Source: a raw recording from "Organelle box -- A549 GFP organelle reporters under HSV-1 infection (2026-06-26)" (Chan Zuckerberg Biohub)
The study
The archive films live human A549 lung adenocarcinoma cells, each well carrying one GFP-tagged organelle marker, either uninfected or given mCherry-tagged herpes simplex virus 1 (HSV-1) at MOI 3, on a spinning-disk confocal.

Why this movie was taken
It is one of 32 infected fields (wells B5, C5) with this marker; 9 uninfected fields (well A5) are the control. It was not chosen for what it shows. Four panels show one field. Top left: GFP-tagged G3BP1, a stress granule marker, as a maximum projection that may not span the full cell depth. Top right: label-free phase, one plane. Bottom left: the virus's mCherry, which fills infected cells, one plane. Bottom right: Hoechst (DNA), one plane. There are 7 frames, at 0, 3, 6, 9, 12, 15 and 18 h after virus was added; 0.352 µm per pixel. Cells can move, divide or detach unseen between frames. Fluorescence is reduced in size, with fixed contrast and gamma 0.7; the brightest parts can saturate. Bleaching, drift and focus are uncorrected. Fields of one well may overlap and are not independent replicates.

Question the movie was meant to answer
Do G3BP1 distribution, cell shape, DNA staining and viral mCherry change over 18 h after HSV-1 is added, and if so when and in which cells?

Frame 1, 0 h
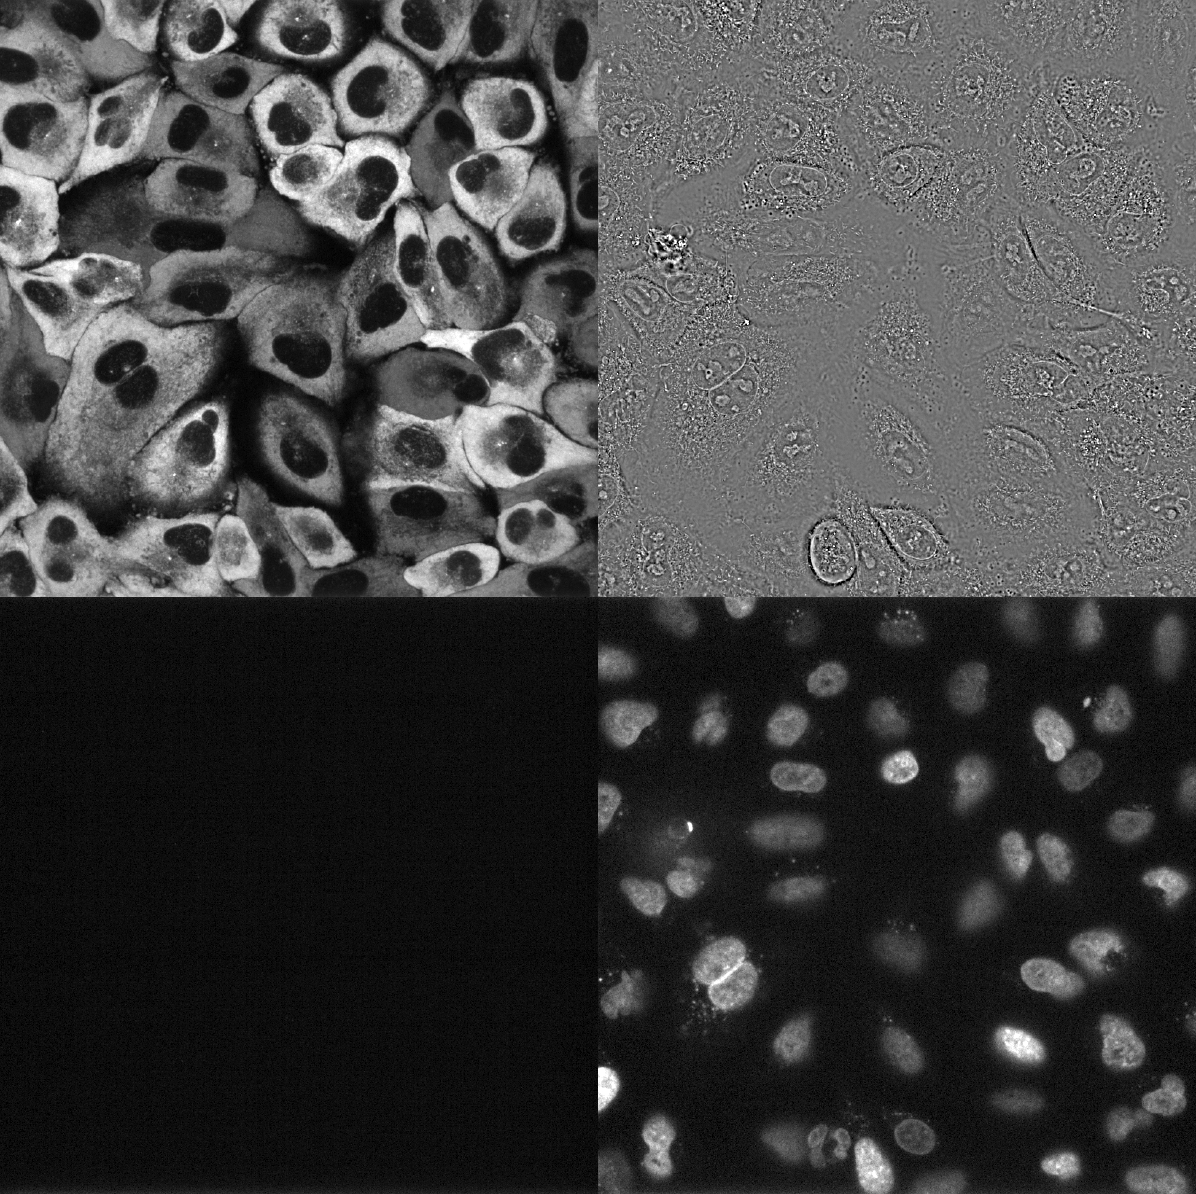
These A549 lung epithelial cells form a nearly confluent sheet that has just met HSV-1, and G3BP1 is still in its resting state. G3BP1 is a cytoplasmic RNA-binding protein. In other work, when stress kinases such as PKR phosphorylate eIF2α and translation initiation stalls, mRNAs released from ribosomes bind G3BP1 and condense with it into stress granules. Double-stranded viral RNA can activate PKR, but HSV-1 carries countermeasures, including ICP34.5, Us11 and the vhs RNase, so wild-type infection often yields few granules. The movie asks which side prevails, and in which cells.

Here G3BP1 is spread through the cytoplasm and largely excluded from nuclei. Its level varies severalfold between neighbours, probably through uneven tag expression. A few cells hold isolated small bright specks, too sparse to indicate a general stress response; whether they are granules is unclear.

No cell shows mCherry above background, as expected before viral genes are expressed, so infected cells cannot yet be identified. Hoechst shows mostly oval or lobed interphase nuclei, and phase shows nucleoli within them. One large spread cell has two closely apposed nuclei. Most cells are flat and attached, though a couple have sharper, rounder outlines, which predate any visible viral expression.

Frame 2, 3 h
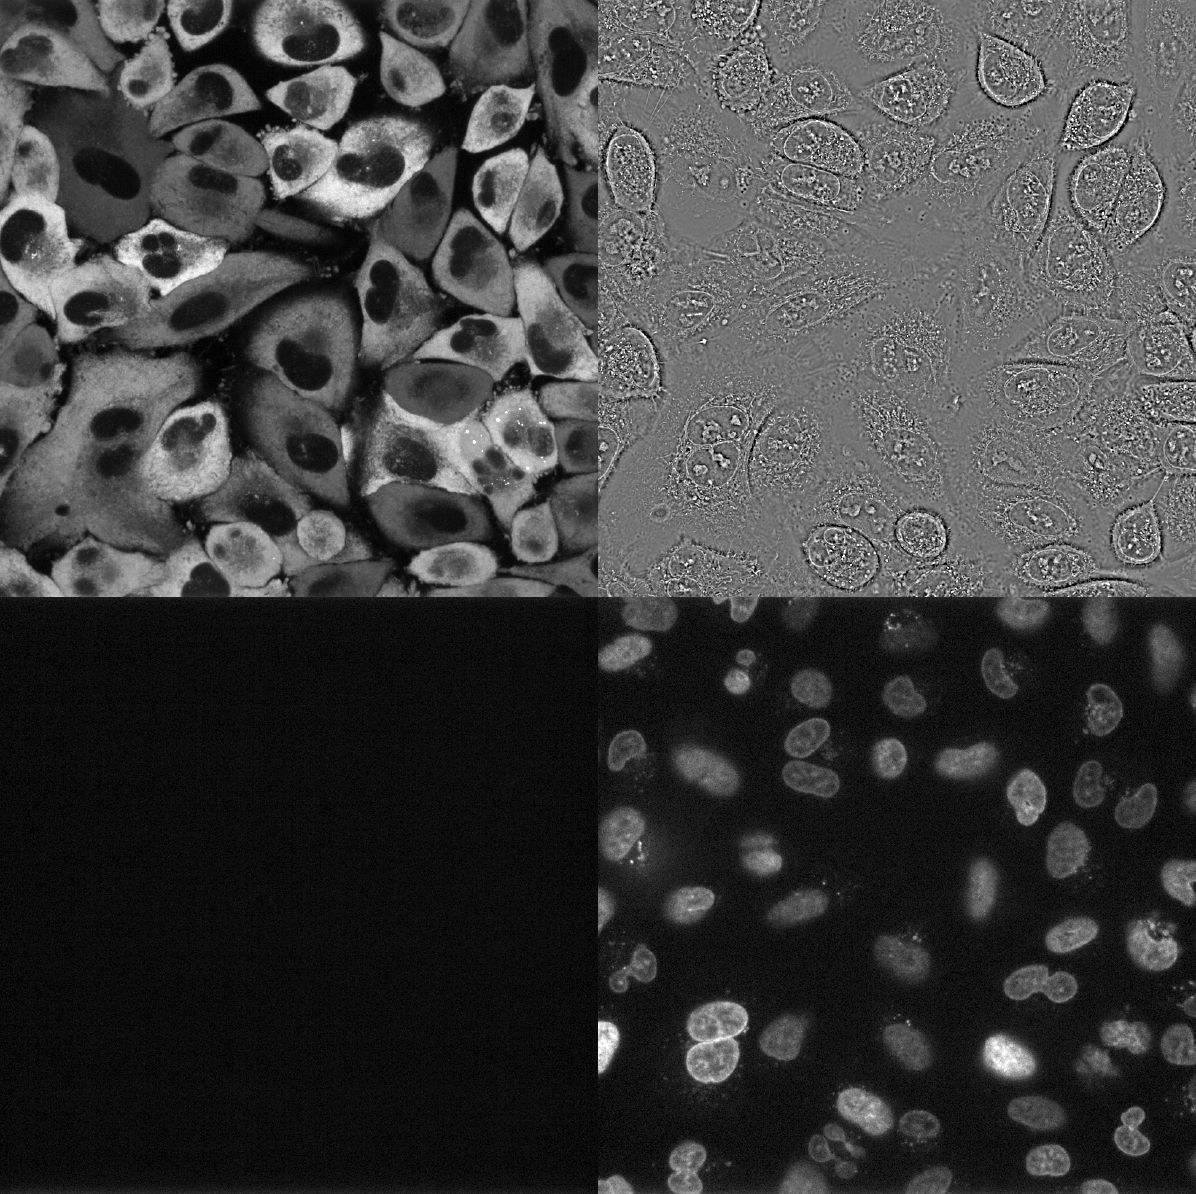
The sheet is beginning to loosen: many cells have pulled in their margins and become more compact and probably taller, so phase shows more sharply outlined bodies. Cells still cover about as much of the field as at 0 h (87% against 89%), so this is a change of cell shape with local gaps rather than a broken sheet. The large binucleate cell remains spread. Uninfected fields at the same age show no such rounding and spread slightly further, which makes culture age or imaging an unlikely cause. Early viral disruption of adhesion or the cytoskeleton is more plausible, although the infected wells also received an inoculum and began denser.

G3BP1 remains diffuse in nearly all cells, so the population shows no general granule response. The exception is a small cluster at the lower right, where two or three adjoining cells now hold several discrete bright G3BP1 puncta. These are plausible stress granules, suggesting locally stalled translation. Their nuclei are lumpy and multilobed in Hoechst, so recent abnormal division or damage unrelated to virus is an alternative trigger.

No mCherry is detectable, even in that cluster. This fits a stage before enough reporter accumulates, but cannot show which cells are infected.

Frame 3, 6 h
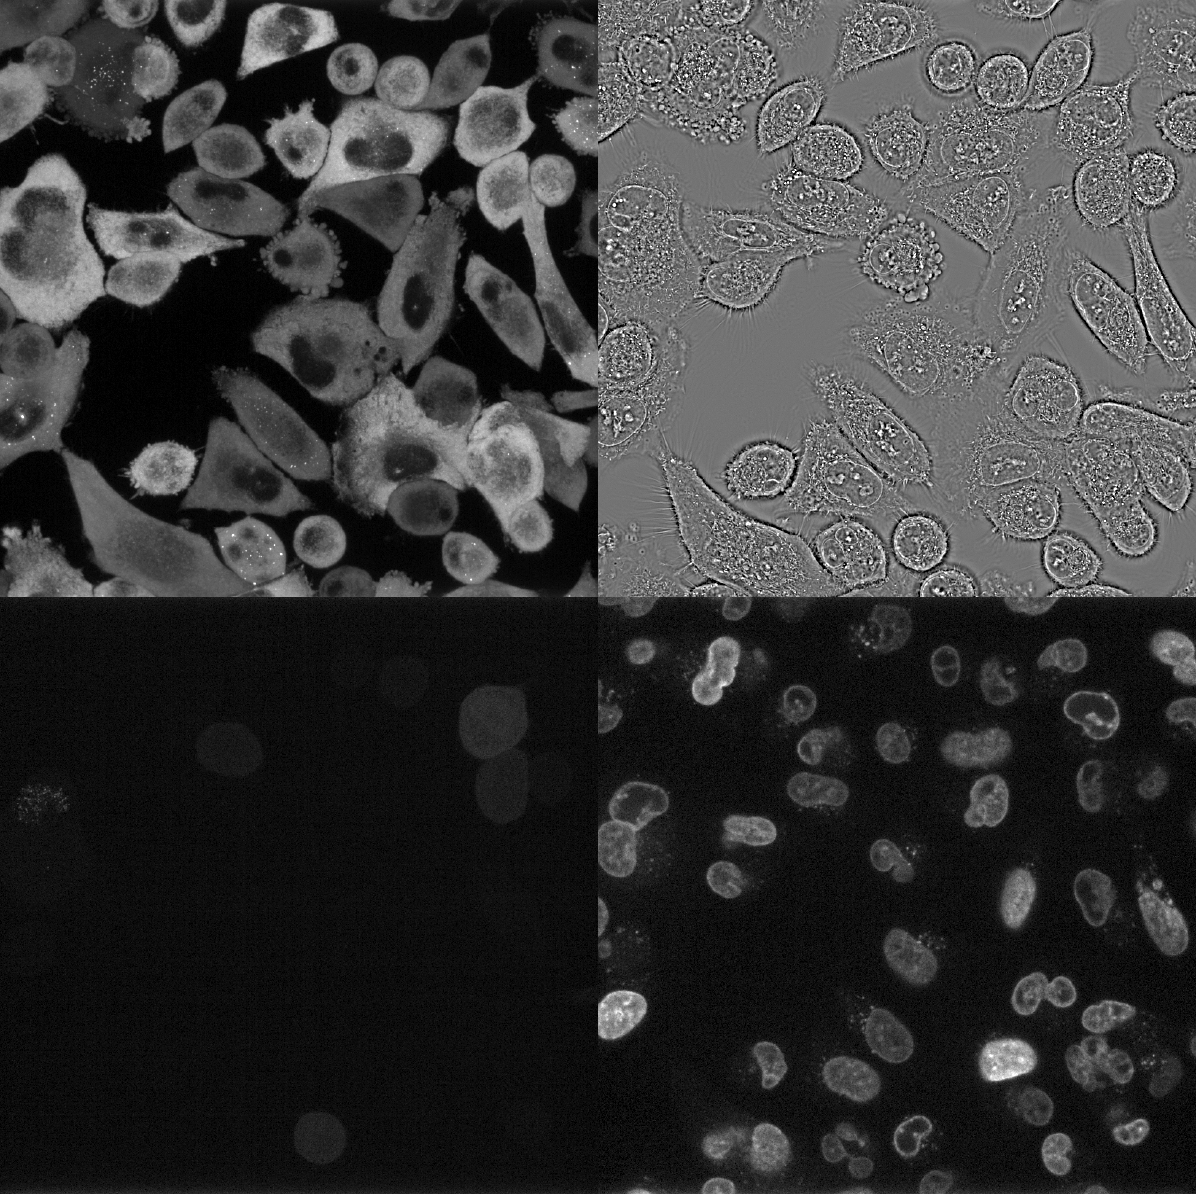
Infection becomes visible in the first cells, and those cells are not the ones forming granules. A handful of compact or rounded cells now carry faint, cell-filling mCherry, so viral gene expression is under way there, while most remain undetectable. In several, Hoechst is displaced into a bright rim around a dim interior, consistent with viral replication compartments pushing chromatin outward. A large binucleate cell, barely above background elsewhere, shows about twenty mCherry specks, nearly all inside the outline of its rimmed nucleus; they are probably intranuclear, but their identity is unclear.

G3BP1 stays largely diffuse in these mCherry-positive cells. Discrete puncta instead appear in scattered mCherry-negative cells. The most striking is a large, weakly G3BP1-expressing cell at upper left with many puncta and an unrimmed nucleus; another has a multilobed nucleus and lacked obvious puncta at 3 h. The earlier lower-right cluster is now mostly diffuse. Viral suppression of eIF2α signalling could explain the split, but the punctate cells may be uninfected or at an earlier stage.

The sheet has now broken up, cell cover falling from 87% to 68% of the field; wide gaps separate rounded cells, and some mCherry-negative cells are blebbing. Uninfected fields gain cover over the same interval. The retraction therefore goes with virus exposure although it extends well beyond detectable mCherry, and is probably an early effect of infection.

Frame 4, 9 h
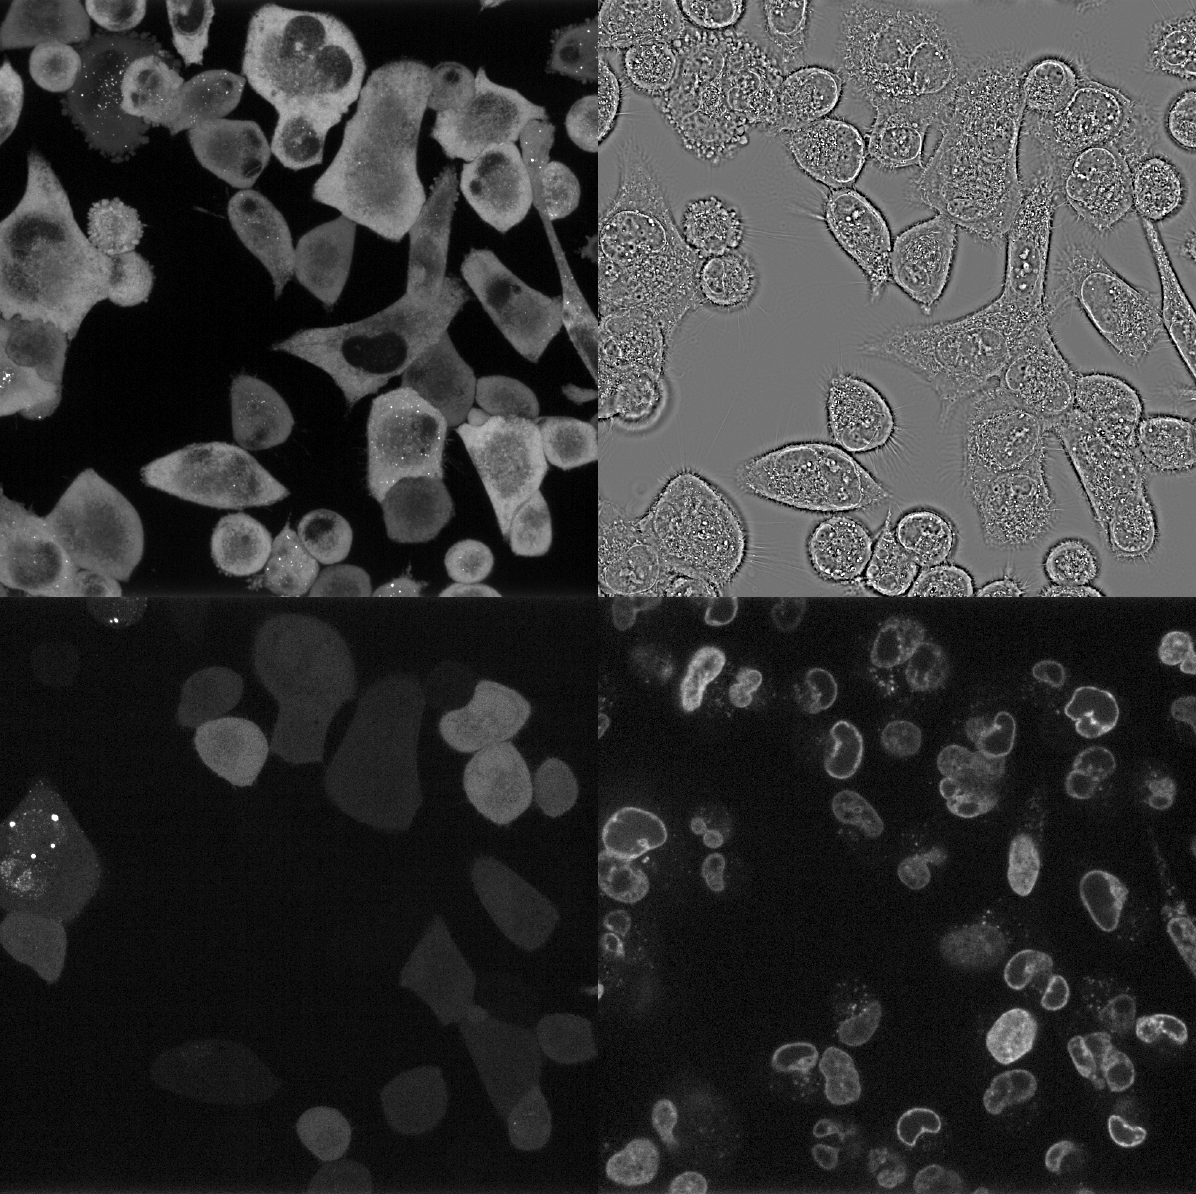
Viral gene expression is now widespread: about twenty cells carry cell-filling mCherry, up from a handful, and the pair of adjoining positive cells at upper right has brightened clearly. The uneven levels suggest staggered or differently productive infections. Most of the brighter cells, and several faint ones, have Hoechst pressed into a thin rim or crescent around a dim interior. That link strengthens the earlier reading that expanding viral replication compartments are displacing host chromatin.

Two cells at the top that were separated by open space at 6 h, both without detectable mCherry, are now joined by a broad neck of cytoplasm. Their mCherry is equal on both sides and through the neck, with three nuclei in all, which favours virus-induced fusion, though close overlap is not excluded.

G3BP1 remains mostly diffuse in positive cells, even large spread ones. The clearest puncta are again in mCherry-negative cells, including the weakly expressing upper-left cell and one with a bright, evenly stained nucleus beside a granule-poor positive neighbour. This fits viral suppression of granules, but does not show that infection dissolved any.

The binucleate cell gains clear cell-wide mCherry and several bright spots over one nucleus, while fine specks now overlie the other. Nearly all lie inside the Hoechst outlines, so they are probably intranuclear.

Rounded and spread cells both express mCherry, so shape alone does not mark infection. A shrunken, blebbing mCherry-negative cell has small separate nuclear pieces but still retains its G3BP1; it may be dying or only contracting.

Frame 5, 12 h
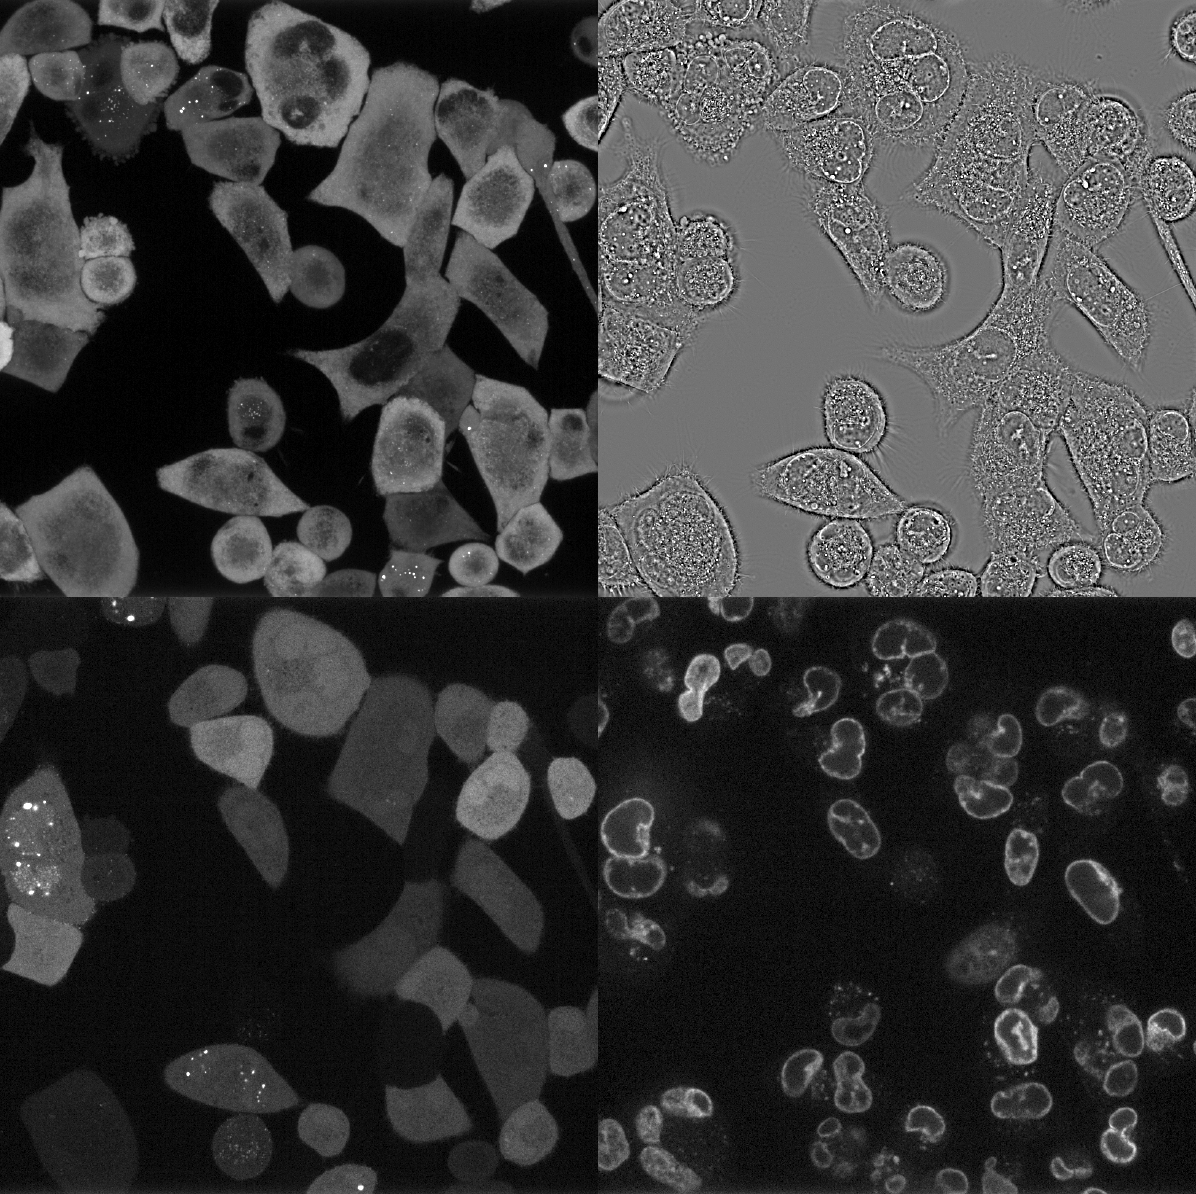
Infection now spreads through much of the sheet: many mCherry-positive cells have brightened, fainter neighbours have crossed detection, and Hoechst forms rims around dim interiors in most nuclei. In the granule-bearing cell with the bright, even nucleus at 9 h, chromatin has moved to the rim and internal patches while mCherry remains barely detectable. Its G3BP1 puncta have faded, as if viral countermeasures were taking hold, though granules can also dissolve spontaneously. That cell was therefore probably already infected, so lack of mCherry does not mean uninfected. The small blebbing cell beside the binucleate one also persists, now with faint mCherry.

The granule split is also not absolute: one upper mCherry-positive cell has gained brighter G3BP1 puncta. Most positive cells stay diffuse.

The large upper cell and the smaller body joined to it at 9 h have merged into one smooth outline with three clustered nuclei and even mCherry. The neck has gone and the nuclei have drawn together, as expected if the two cells fused into a small syncytium.

Bright mCherry spots have multiplied in the binucleate cell and appeared in a spindle-shaped one, again mostly within the rimmed nuclei and without matching G3BP1 puncta. They are therefore probably not stress granules, which are cytoplasmic.

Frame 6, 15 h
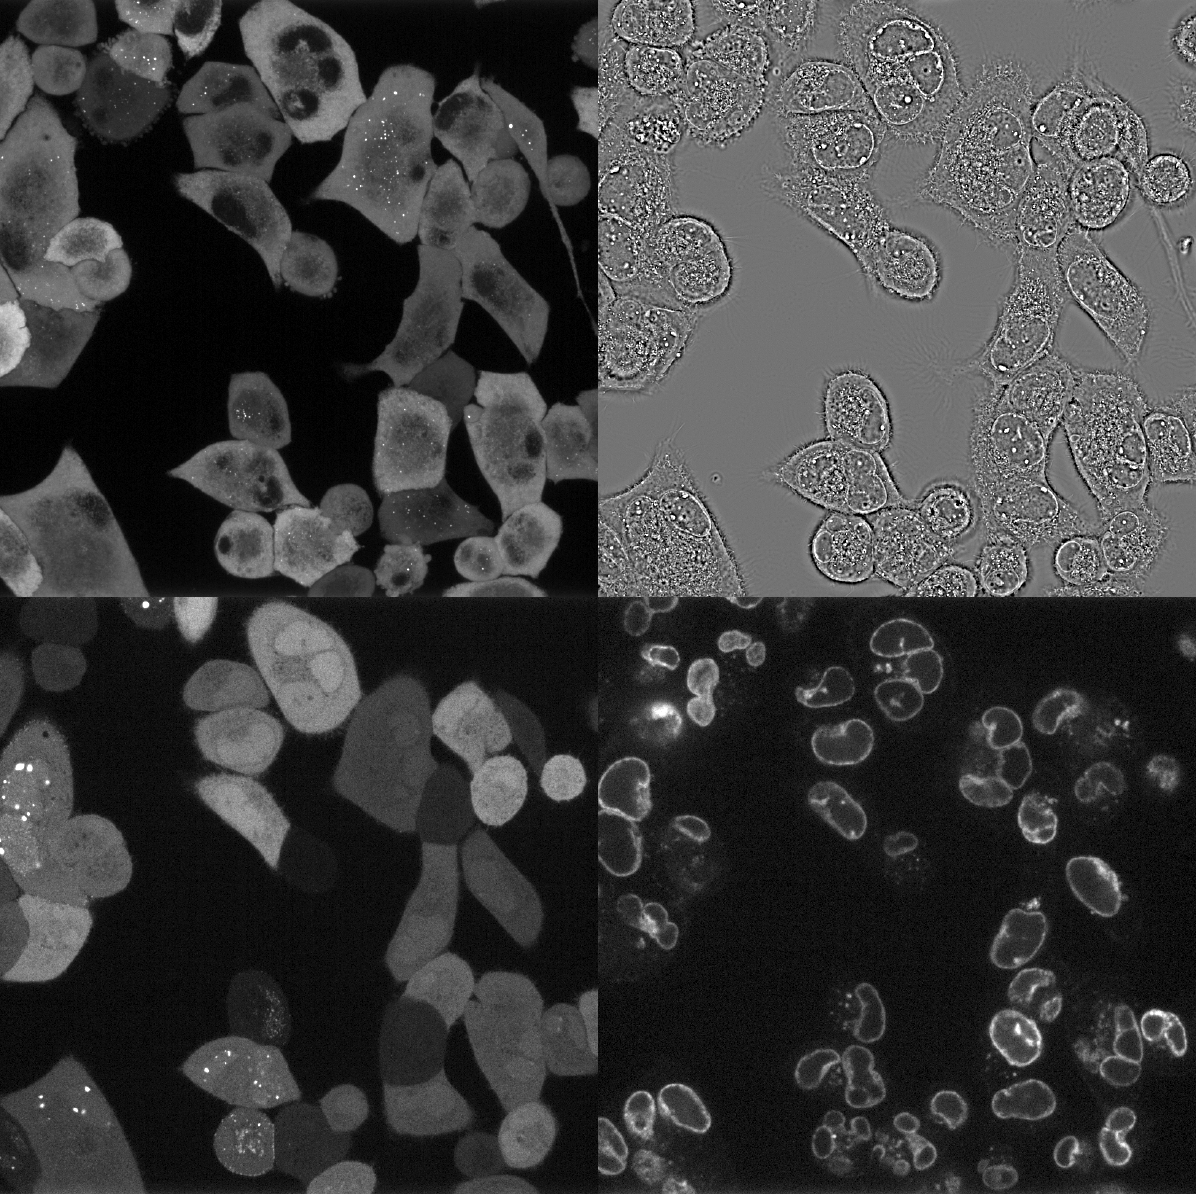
Viral expression is still deepening, and the host nucleus is being remodelled along with it. The cell that trailed a process at 12 h, with an evenly stained nucleus, has retracted and narrowed. Its mCherry has risen while its Hoechst has moved to a rim, a change seen within one cell that fits an enlarging replication compartment. The large upper cell keeps one outline around three nuclei, as a syncytium would. Two of its nuclei now exceed the cytoplasm in mCherry, perhaps because organelles exclude less reporter there.

The G3BP1 split has largely broken down: most discrete puncta in the field now lie in mCherry-positive cells, partly because most cells are positive. The broad spread cell beside the multinucleate one, the binucleate cell and a dim cell lower down have all gained many small puncta, while those in the upper positive cell noted at 12 h have become smaller and dimmer. Late translational stress may be escaping viral suppression, but the small puncta could be other G3BP1 assemblies. Most positive cells remain diffuse. A blebbing, mCherry-negative cell at upper left with unrimmed nuclei holds bright puncta, so uninfected or poorly expressing cells can still mount the response.

Bright mCherry spots now also appear in the large lower-left cell, over its two rimmed nuclei, while its G3BP1 stays diffuse, again arguing against stress granules. Beside the binucleate cell lies a granular body with condensed Hoechst, probably a dead cell's remains.

